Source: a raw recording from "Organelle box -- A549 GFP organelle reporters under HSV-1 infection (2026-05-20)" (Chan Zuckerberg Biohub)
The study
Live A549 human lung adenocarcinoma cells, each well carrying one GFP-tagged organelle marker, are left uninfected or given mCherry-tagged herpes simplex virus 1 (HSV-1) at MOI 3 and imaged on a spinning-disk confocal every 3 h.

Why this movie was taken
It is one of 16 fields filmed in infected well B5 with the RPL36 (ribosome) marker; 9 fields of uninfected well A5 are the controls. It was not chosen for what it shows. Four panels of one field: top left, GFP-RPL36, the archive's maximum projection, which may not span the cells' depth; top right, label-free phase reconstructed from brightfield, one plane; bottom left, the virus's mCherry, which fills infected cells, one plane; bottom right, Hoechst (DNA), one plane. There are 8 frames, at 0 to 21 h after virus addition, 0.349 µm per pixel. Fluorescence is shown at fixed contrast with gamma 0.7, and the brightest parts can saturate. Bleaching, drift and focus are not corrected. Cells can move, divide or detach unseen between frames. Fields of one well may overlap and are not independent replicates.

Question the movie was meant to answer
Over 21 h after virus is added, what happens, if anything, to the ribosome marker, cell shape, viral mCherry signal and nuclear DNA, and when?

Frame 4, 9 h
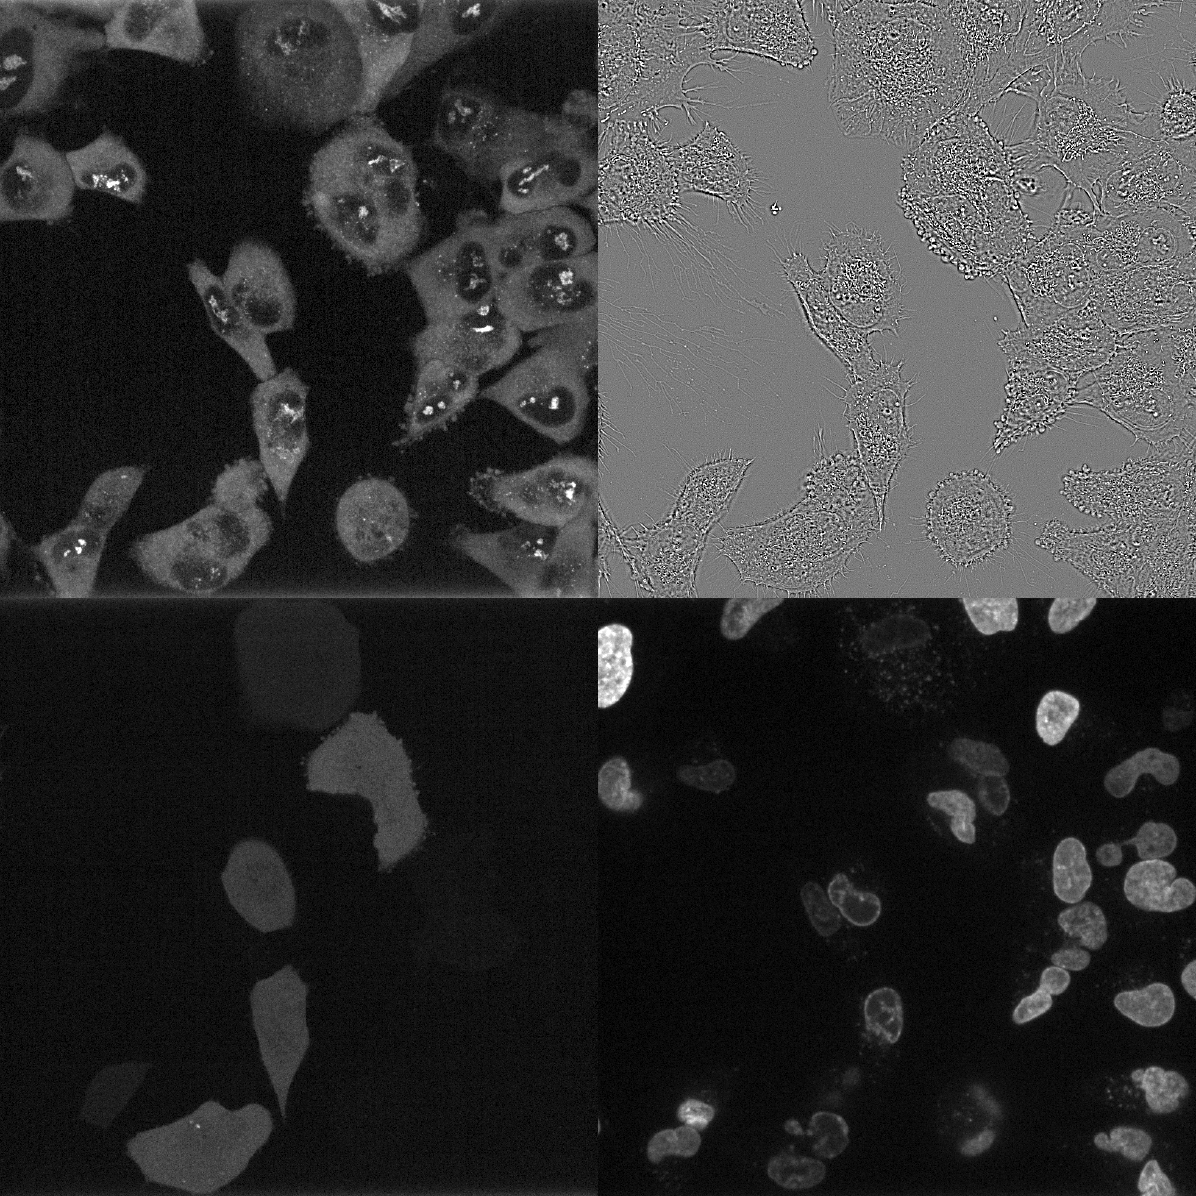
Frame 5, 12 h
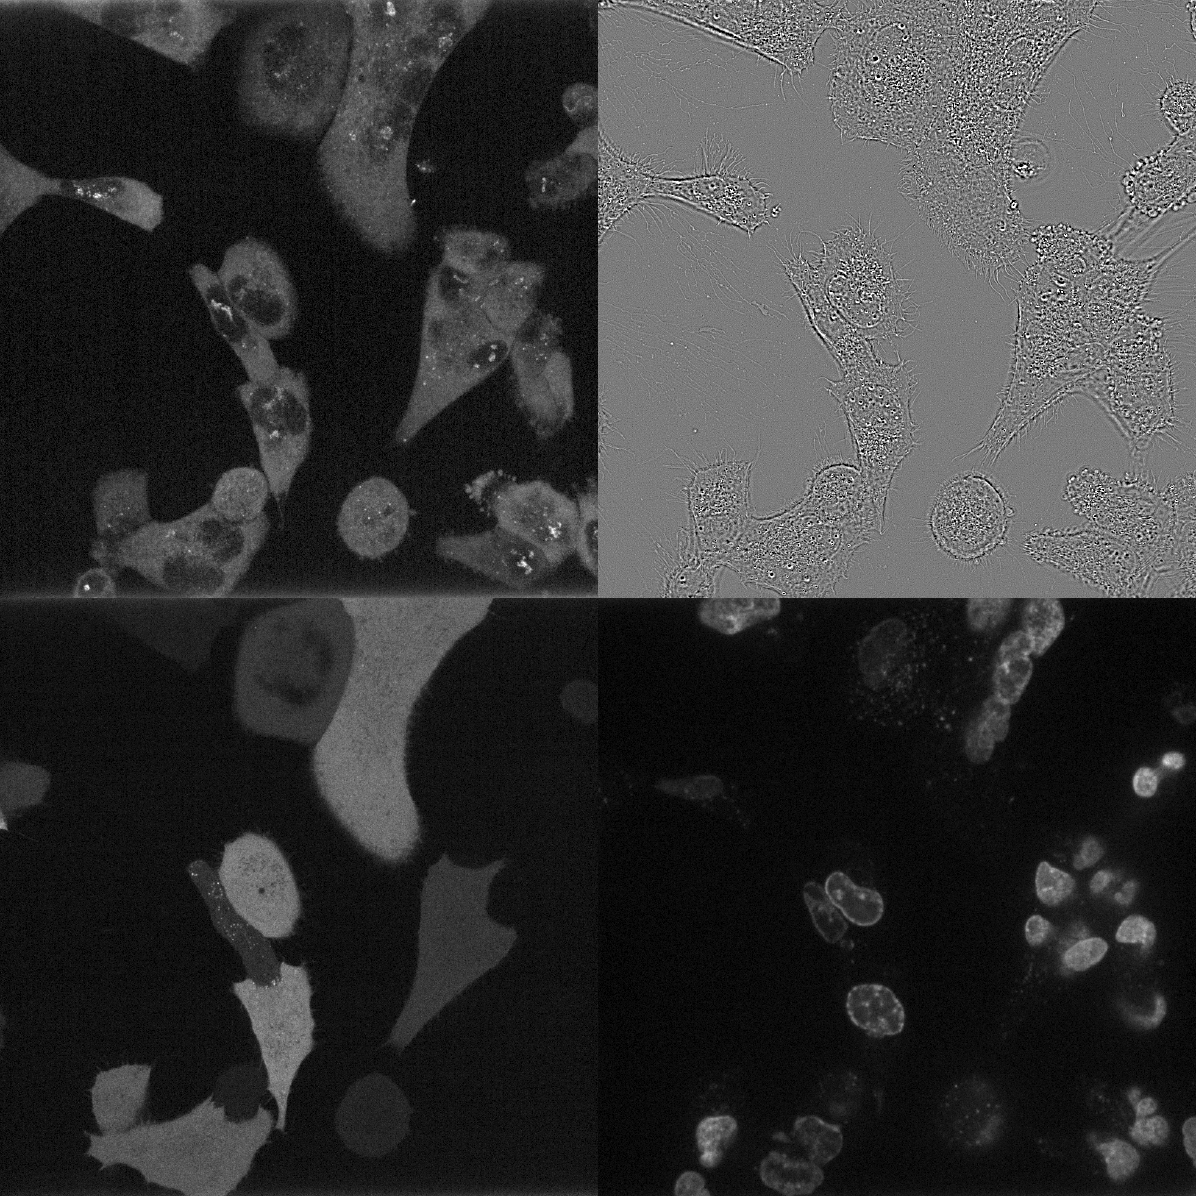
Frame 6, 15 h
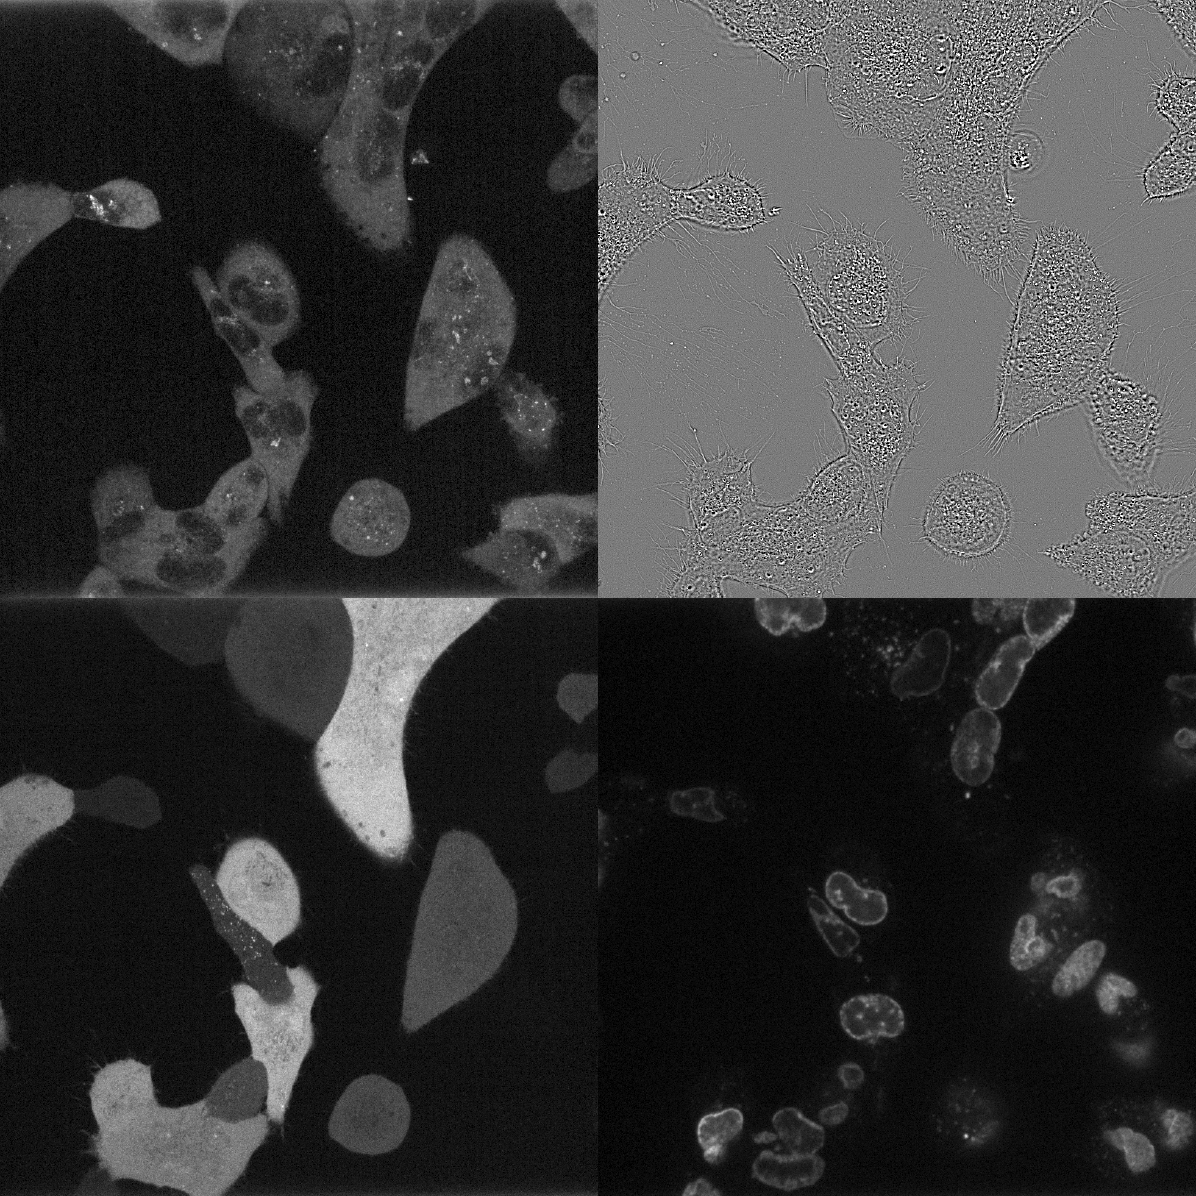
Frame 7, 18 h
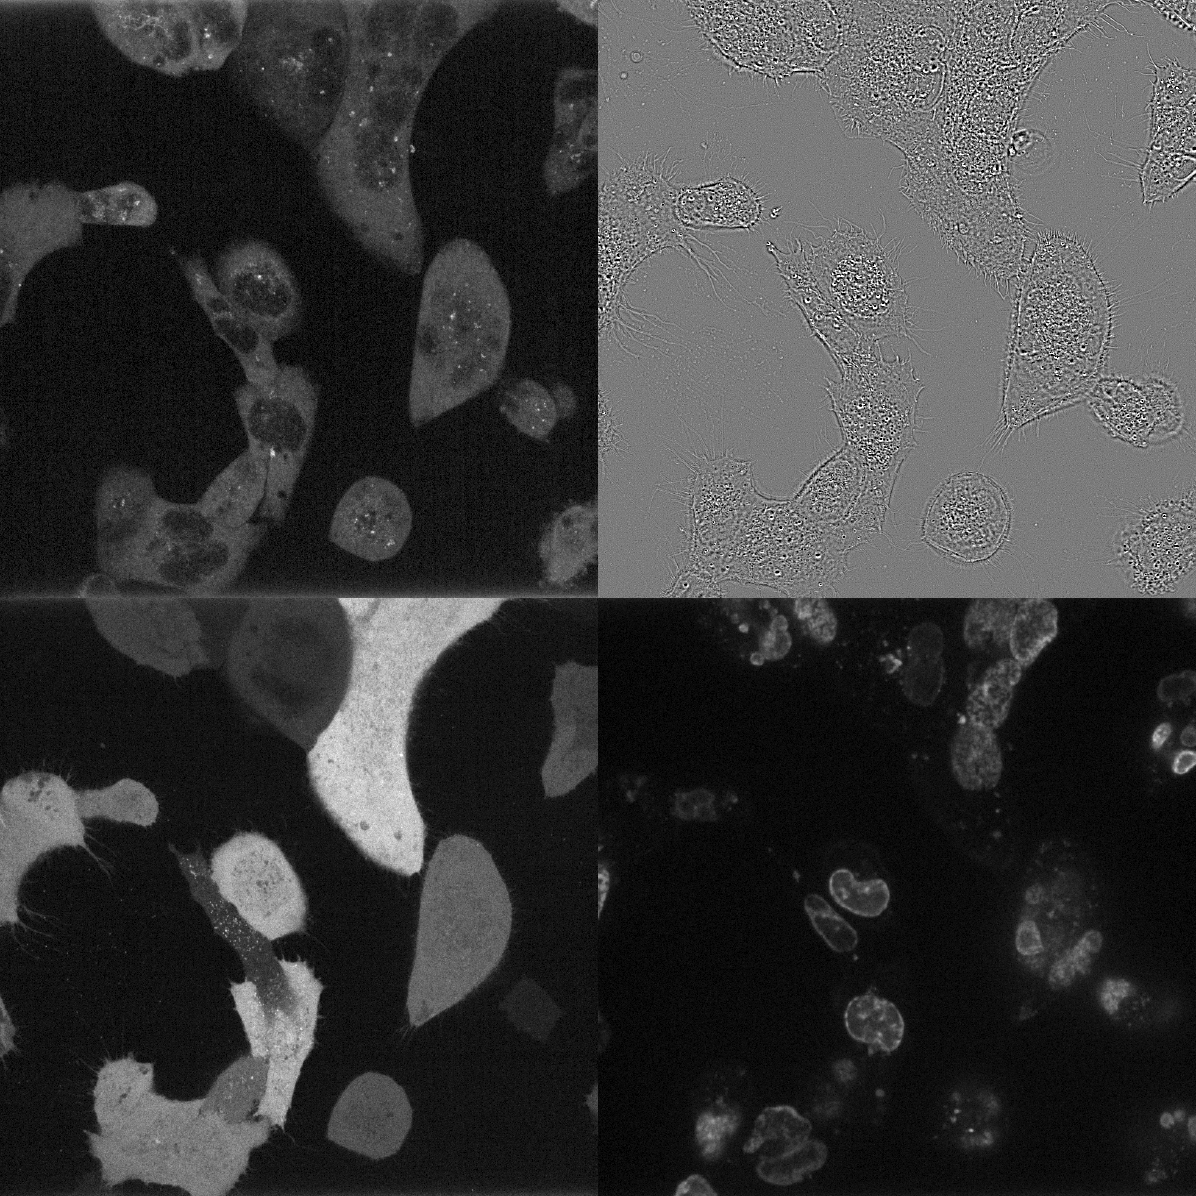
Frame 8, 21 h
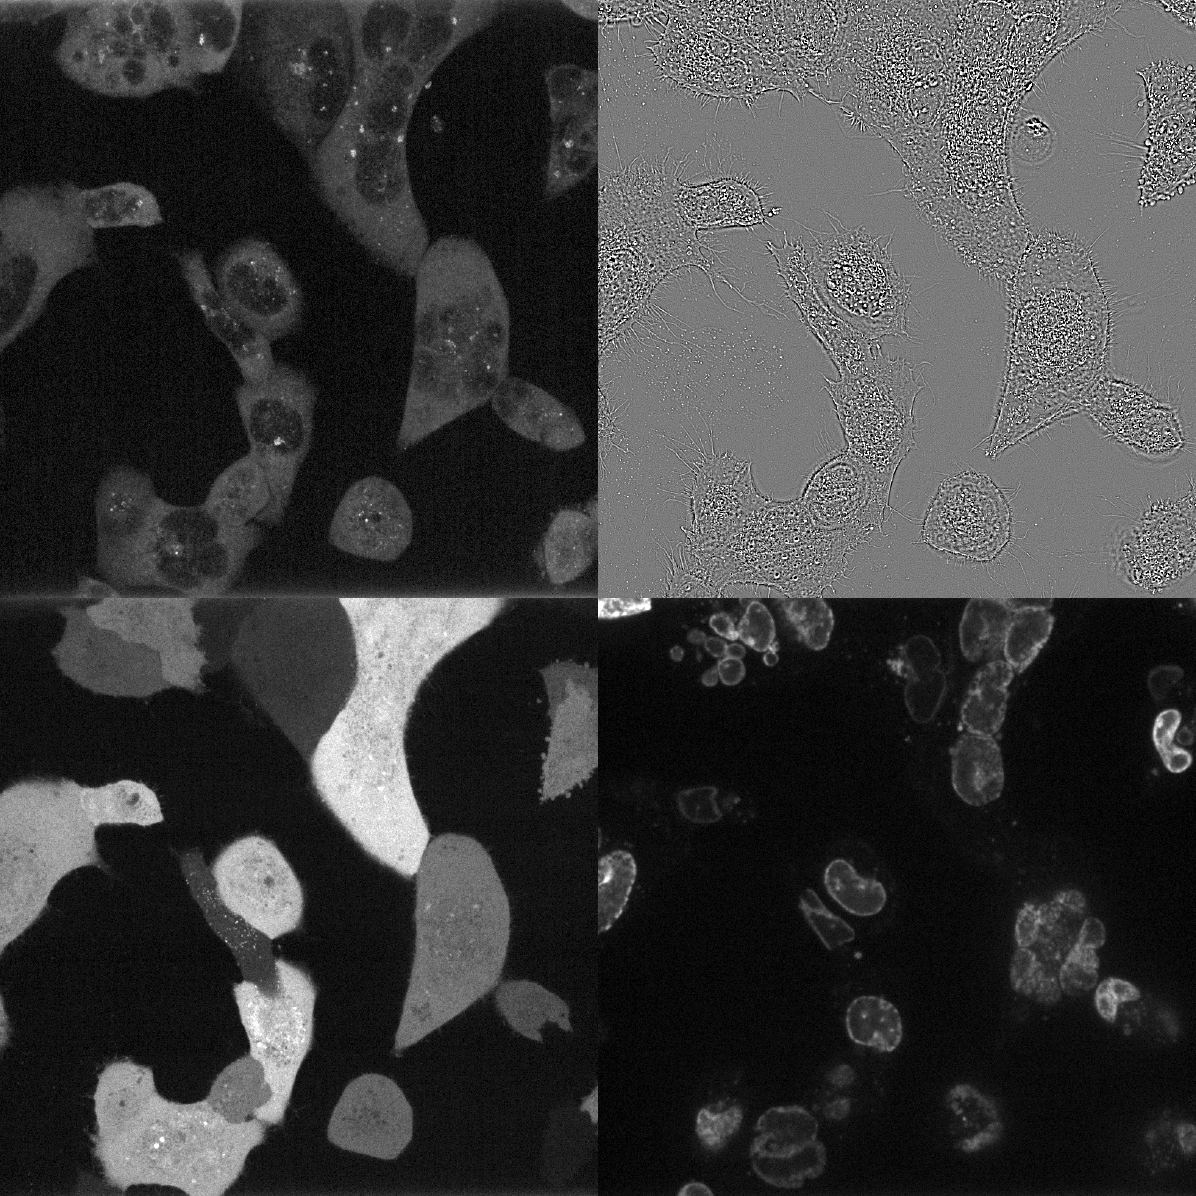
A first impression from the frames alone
Fusion-competent infected bodies stop fusing: probable fusions cluster at 9-15 h, and later or longer contacts stay sealed. Seen: the long syncytium forms by 12 h and the right-hand one by 15 h. The large dim reporter-positive cell lies against the long syncytium from 12 to 21 h with a sharp mCherry step along a wide border. The two syncytia come into contact by 18-21 h and keep different mCherry levels. Known: soluble mCherry should spread through a shared cytoplasm well within 3 h, and gD made by infected cells can tie up entry receptors and block re-entry. Inference: fusion may have a limited time window, or may require a partner not yet displaying much gD, so that infected-infected borders become refractory. This is more specific than contact or no contact, because both syncytia had probably already fused. The narrow cell is a partial counterexample, since it was reporter-negative beside positive cells at 9 h and still did not merge.

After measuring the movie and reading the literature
Some infected-cell borders stay sealed; fusion still continues
Many neighbouring herpes-infected cells keep separate contents for hours, as first reported, but one clear merger at 15–18 h and one probable merger at 18–21 h in other fields of the same well show that fusion does not simply stop by 15 h.

The test that the claim most needs, fusion rate per contact by time and reporter level, could not be run: four of 16 infected fields were available and contacts were hand-picked. Viral gD and its receptor are not imaged, so the proposed cause is untested.

The first reader saw infected cells that had apparently fused by 15 h and then kept sharp borders with infected neighbours. The borders are real. The large dim cell stays at 84–108 linear units from 12 to 21 h while the long syncytium beside it rises from 256 to 763, which a shared cytoplasm would not normally allow. Across four fields, 8 of 11 scored contacts keep at least a 1.5-fold step at 21 h; the other three are uninformative. The reader's second border is weak: a dark gap remains at 18 h, leaving one frame of contact.

The claim that fusion ends by 15 h fails on one clear and one probable event. In B5_11 a bright cell and a nearly reporter-negative neighbour become one flat, multinucleated body between 15 and 18 h. Area doubles, mean mCherry halves and total mCherry is conserved to about 4%. In B5_1 two positive cells with a clear seam at 18 h are one even body at 21 h. Against that reading, its total mCherry rose 1.8-fold, so synthesis may have contributed to the equal levels. Some borders are also sealed by 9–12 h, so sealing is not special to late contacts.

Several tempting fusions failed: the left stub, the B5_11 triangle and the bottom-left pair keep a seam, overshoot, or had matching levels beforehand.

Could the data handling produce this? Gamma was inverted and saturation is negligible in the main movie. mCherry is a single plane and GFP a projection, so overlap can imitate a sealed border, and uneven thickness can imitate a modest step. Neither easily explains a seven-fold step that persists, or area doubling with conserved signal. Three-hour gaps hide the fusion moment.

The simplest account is sporadic, pair-specific fusion continuing past 15 h, among mostly non-fusing contacts. Early clustering in this field probably reflects crowding before cells retract (inference). A graded effect of infection state remains open, since the clear late merger had a nearly negative partner.

The record has no paper. The nearest opened paper, PMC5962101, already reports that a syncytial gB mutant prefers uninfected neighbours; PMC10950026 links gD to nectin-1 loss and superinfection exclusion. What is left as new is a live illustration in A549 cells from one well.

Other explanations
1. An absolute time window closing by about 15 h. For: the main field alone. Against: the B5_11 merger (clear), the B5_1 merger (probable), and borders sealed by 9–12 h. About 5%. A gradual fall in fusion rate is not excluded, because rates were not measured.
2. Partner-state refractoriness (gD displayed, receptor lost). For: 8 of 11 positive contacts unfused at 21 h; the clear late merger was with a nearly reporter-negative partner (16); gD removes nectin-1 and blocks superinfection in keratinocytes (PMC10950026); a gB syncytial mutant prefers uninfected neighbours (PMC5962101). Against an absolute rule: the probable B5_1 merger of two positive cells (79, 145), near the level of the unfused large dim cell (84–108). Also against: the narrow cell, reporter-negative at 9 h by the first reader's account, did not merge. mCherry does not measure gD. A graded version is about 30% and can coexist with the best account.
3. Sealed borders are overlaps or narrow gaps. mCherry is one plane; the two syncytia had a gap at 18 h, and B5_3 flaps overlap. About 25% for any given border.
4. The mergers are overlap or replacement, not fusion. About 10% for B5_11 (area doubles, signal conserved). About 30% for B5_1, because total mCherry rose 1.8-fold.

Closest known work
Nearest, PMC5962101 (opened, passages): HSV-1 fusion in Vero cells by nuclear counts. It says cell fusion is rare in HSV-1 infections and that gB.A855V 'prefers to drive fusion with neighboring uninfected cells', with a higher baseline at low MOI. Same: infected–infected pairs fuse poorly. Differs: a syncytial mutant and salubrinal treatment, no live scoring of single borders by mCherry mixing.
PMC10950026 (opened, passages): newly made gD removes nectin-1 in keratinocytes and excludes superinfection. Same: the proposed mechanism. Differs: virus entry, not cell–cell fusion.
PMC13556964 (opened, passages): review of syncytium-forming HSV-1, describing fusion with adjacent uninfected tumour cells; no time window in the passages read.
PMC4810564 and PMC9241892 (search openings only): gD-independent superinfection exclusion; entry, not fusion.
Left as new: only the live A549 illustration of single borders that hold or merge.

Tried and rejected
- First background ROI contaminated at 18–21 h, giving negative values; replaced by a percentile background.
- Narrow-cell ROIs at 18–21 h slipped off the cell (7 and 9); not used.
- Bottom-left pair at 12–15 h rejected as proven fusion: levels already equal at 12 h (187 vs 197), then 392 vs 289, and a GFP notch persists.
- Left stub rejected as proven fusion: a step remains at 18 h (1.44-fold), and equality at 21 h (1.03) is uninformative because elsewhere the stub reads brighter than the body.
- B5_11 triangle rejected: it overshoots its neighbour (626 vs 526) with a visible seam.
- Bright B5_3 strip: a separate bright cell; the line placed there was uninformative (1.11).
- GFP segmentation of the B5_11 pair before and after failed, because cells joined into one region; no GFP area check was obtained.
- Signal conservation in B5_1 was tested and failed.
- Not possible: scoring all 16 fields.

